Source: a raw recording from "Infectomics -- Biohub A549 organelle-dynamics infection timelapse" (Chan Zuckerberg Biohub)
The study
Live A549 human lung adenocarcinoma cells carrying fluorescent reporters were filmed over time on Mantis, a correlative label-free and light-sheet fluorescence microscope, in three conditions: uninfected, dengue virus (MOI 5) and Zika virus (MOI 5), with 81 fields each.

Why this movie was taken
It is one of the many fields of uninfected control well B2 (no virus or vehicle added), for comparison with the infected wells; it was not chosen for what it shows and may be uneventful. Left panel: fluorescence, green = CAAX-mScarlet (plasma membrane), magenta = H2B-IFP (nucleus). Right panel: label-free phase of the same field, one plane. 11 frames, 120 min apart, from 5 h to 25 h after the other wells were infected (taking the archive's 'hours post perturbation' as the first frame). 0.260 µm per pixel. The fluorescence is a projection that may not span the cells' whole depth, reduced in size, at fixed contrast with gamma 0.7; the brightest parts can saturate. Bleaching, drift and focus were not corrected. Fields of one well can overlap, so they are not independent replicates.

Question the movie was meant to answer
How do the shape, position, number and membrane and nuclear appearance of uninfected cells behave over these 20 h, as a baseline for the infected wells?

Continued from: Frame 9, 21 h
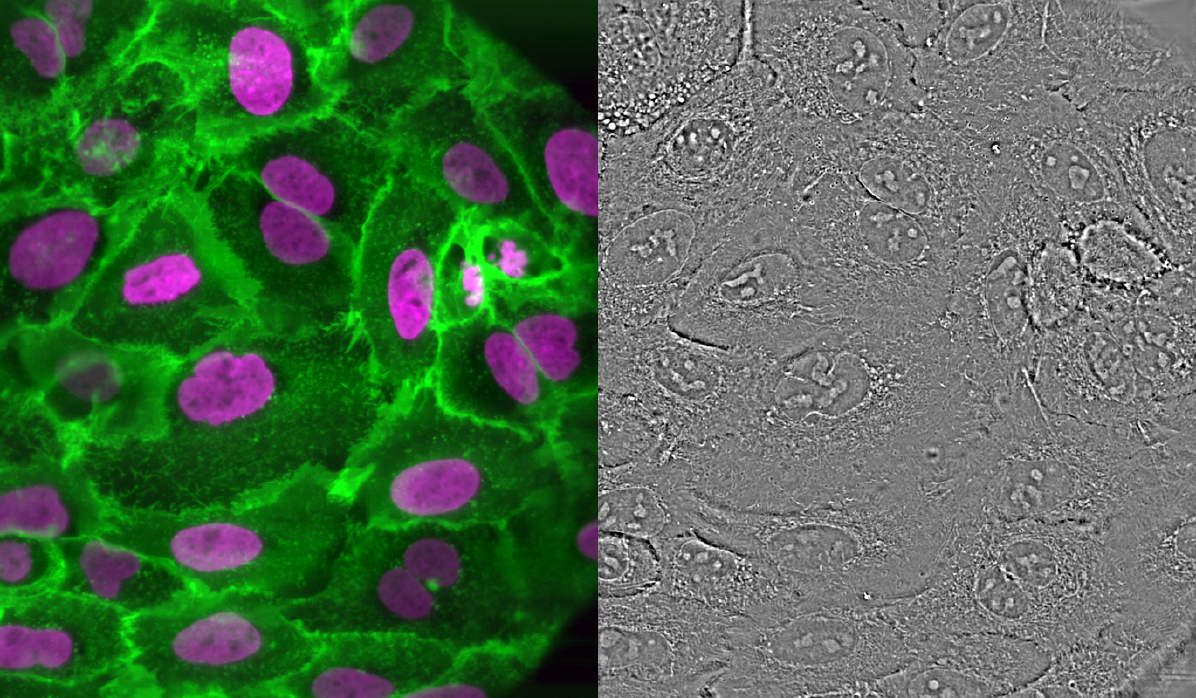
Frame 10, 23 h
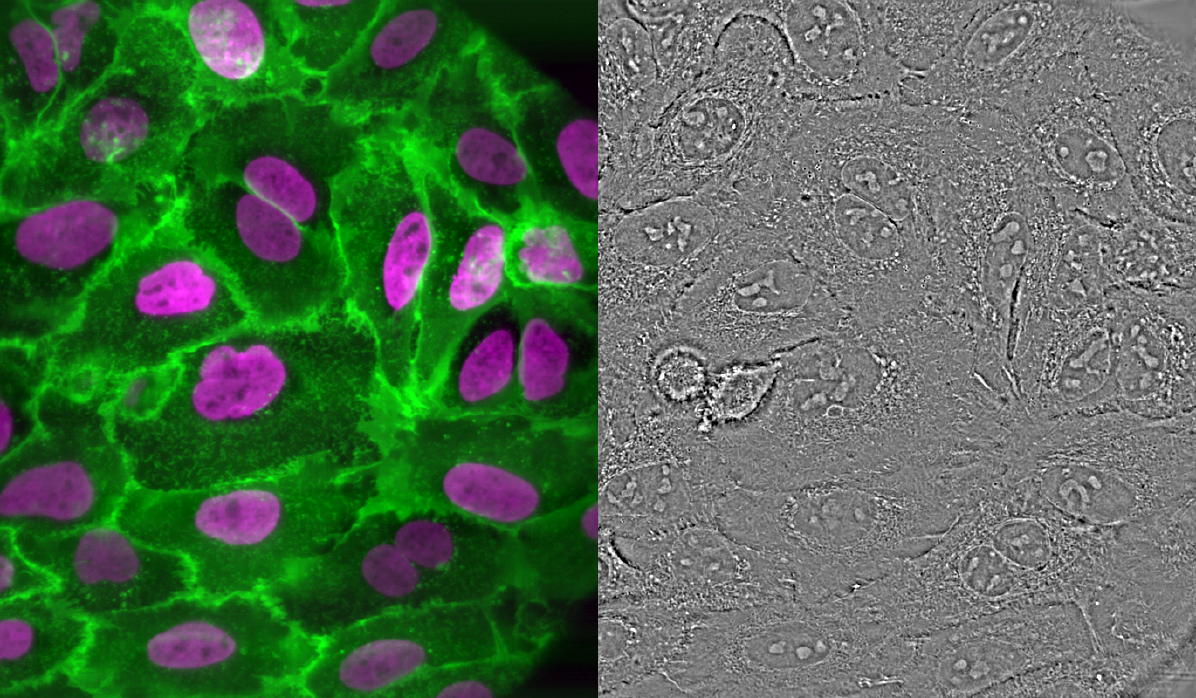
The compact pair beside the former place of the brightest-H2B cell has progressed into interphase, supporting mitosis over apoptosis. Their condensed H2B masses have become much larger, decondensed nuclei. The left daughter has flattened, with an elongated, faintly scalloped nucleus; the right remains compact, with dense CAAX and a lumpier nucleus, so respreading is uneven. Small rounded buds now project from the right nucleus on the side where the suspected micronucleus lay, so that chromatin may have rejoined the nucleus or still lie against it. The smoother pair below has also moved its nuclei slightly apart, as settling daughters do.

At the left, the weakly H2B-labelled flat cell has been replaced by two small, touching bodies with strong phase rims, while neighbours cover its former substrate. CAAX outlines both faintly, and each holds a small, dim H2B mass, one much fainter than the other. Two matched bodies each with chromatin suggest that the cell has just divided into tall daughters partly missed by the projection. Shrinkage and breakup of a dying cell are less likely but not excluded.

The large left nucleus is deeply notched again, so its clefts fluctuate without disappearing. The probable binucleate cell keeps its pair.

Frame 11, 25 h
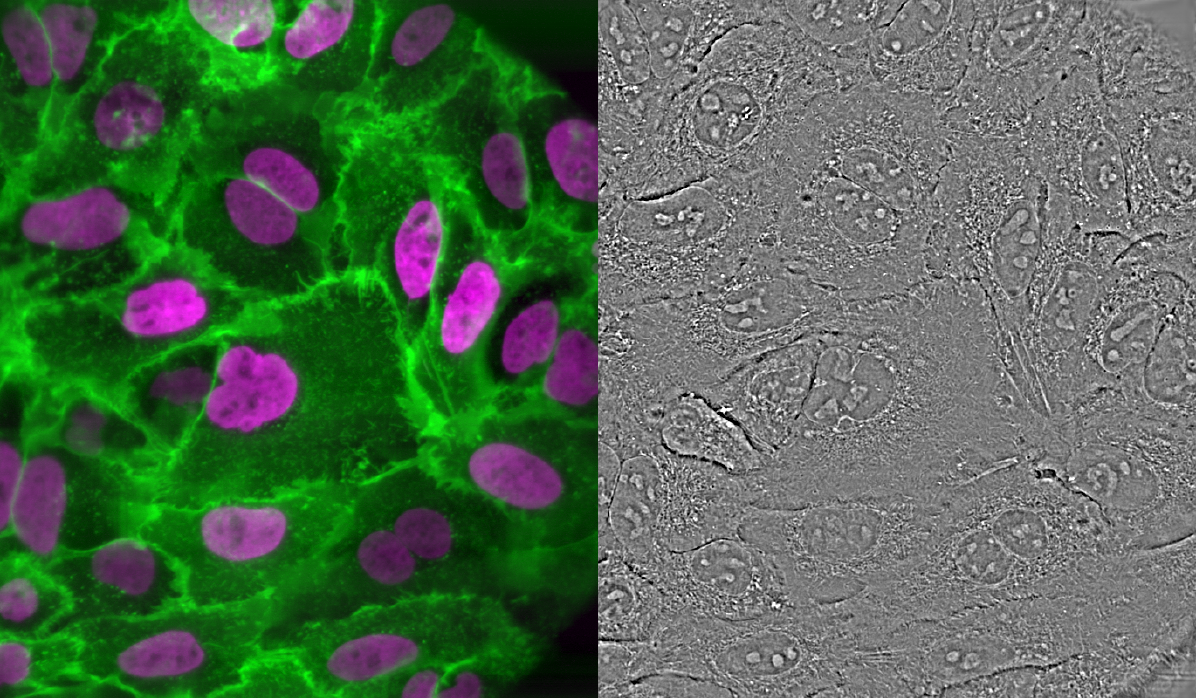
The weakly H2B-labelled pair at the left is settling as two daughters. Two dim nuclei now lie near the earlier phase-bright bodies, with combined H2B close to that of the former single cell. The one beside the large notched nucleus belongs to a flattened cell with nucleolus-like structures in phase, while its probable sister keeps a strong phase rim and is still respreading. Growing interphase nuclei make death of that cell unlikely.

On the right, the left daughter of the budded-nucleus cell has settled, its nucleus now a smoother, elongated oval. Its compact sister has probably slid out of view: two small H2B bodies, like the buds on its nucleus at 23 h, just show at the field edge level with its former place. Nearby, the left daughter of the first division still carries a thin H2B thread from its nucleus, so this chromatin abnormality has lasted through many hours of interphase.

The large cell has advanced its border to the right, while its nucleus keeps a deep notch, now facing the new neighbour. The probable binucleate cell keeps its pair. Thus these uninfected cells show crawling, division, transient rounding and both reversible and persistent nuclear irregularity, none of which would alone indicate infection.

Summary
These A549 cells behave as a living, loosely joined epithelial sheet: they crawl and slide past one another, close gaps, exchange neighbours and divide without the sheet coming apart. At 5 h the layer had small gaps. Between 7 and 11 h, spreading cells closed a central opening that CAAX-labelled fibres had bridged; a small cleft above it, seen at 13 h, was closed by 15 h. Contacts kept remodelling afterwards, and another gap opened at 17 h and was covered by 19 h.

Divisions were mostly inferred from their products: probable daughters at 7 h, a doubtful pair at 15 h, and a weakly labelled cell that probably divided between 21 and 23 h. The best sequence is a cell rounded around condensed H2B at 19 h, followed by two flat interphase cells at 21 h that together hold about the parent's H2B. Beside them, the budded-nucleus cell had probably just divided, and that pair's chromatin decondensed by 23 h. After the first division a thin H2B thread, probably a chromatin bridge, trailed from a daughter nucleus.

Some nuclear lobes relaxed as cells moved or settled, while others lasted. A probable binucleate cell kept its paired nuclei throughout. No death was established.

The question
The movie answers partly. Shape and position change continually: cells spread, wedge between neighbours (11 h) and round transiently (19 to 23 h). By a rough count, visible nuclei rise from about 23 at 5 h to about 32 at 25 h, but edge crossings mean this is not a division rate. CAAX stays mainly at ruffled, serrated borders and fibres, densest around compact cells (15, 21 h). Most nuclei are smooth ovals with nucleoli; lobed nuclei (5, 11, 25 h) and condensed chromatin (19, 21 h) also occur without virus. The 120 min interval misses most mitoses and breaks identities. The average nuclear H2B signal fell by roughly 40% here, and similarly in another field of this well, so probable bleaching and early saturation limit intensity comparisons over time. One field cannot give baseline frequencies, and no infected well is seen here.

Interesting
1. Lobed nuclei differ in persistence. The wedged cell's folds at 11 h were gone by 15 h, whereas the large left nucleus stayed cleft to 25 h. Deformation could explain the first, and lamina defects or aneuploidy the second. I am fairly sure of the difference, not the cause. Ten-minute tracking followed by lamin A/B1 staining and DNA content would test it.

2. The probable binucleate cell shows no division for 20 h while neighbours appear to divide. It may be arrested after failed cytokinesis, or simply cycling slowly. Binucleation is likely but unproven; arrest is a guess. Volumetric membrane imaging, a FUCCI reporter and p53/p21 staining would help.

3. The H2B thread from a daughter of the 7 h division curled from the right nucleus at 9 h, stretched at least about 40 µm from the left one at 11 h, and a length remained on the left nucleus to 25 h. Induced chromatin bridges in other human cells have a median lifetime of about 10 h and are stretched and broken by migration and actomyosin (PMC7347108). A bridge or its broken stub is likely, but the far end was never followed and the breakage time is unknown. Faster imaging with a BAF reporter, which marks stretched bridges better than histones do, would test it.

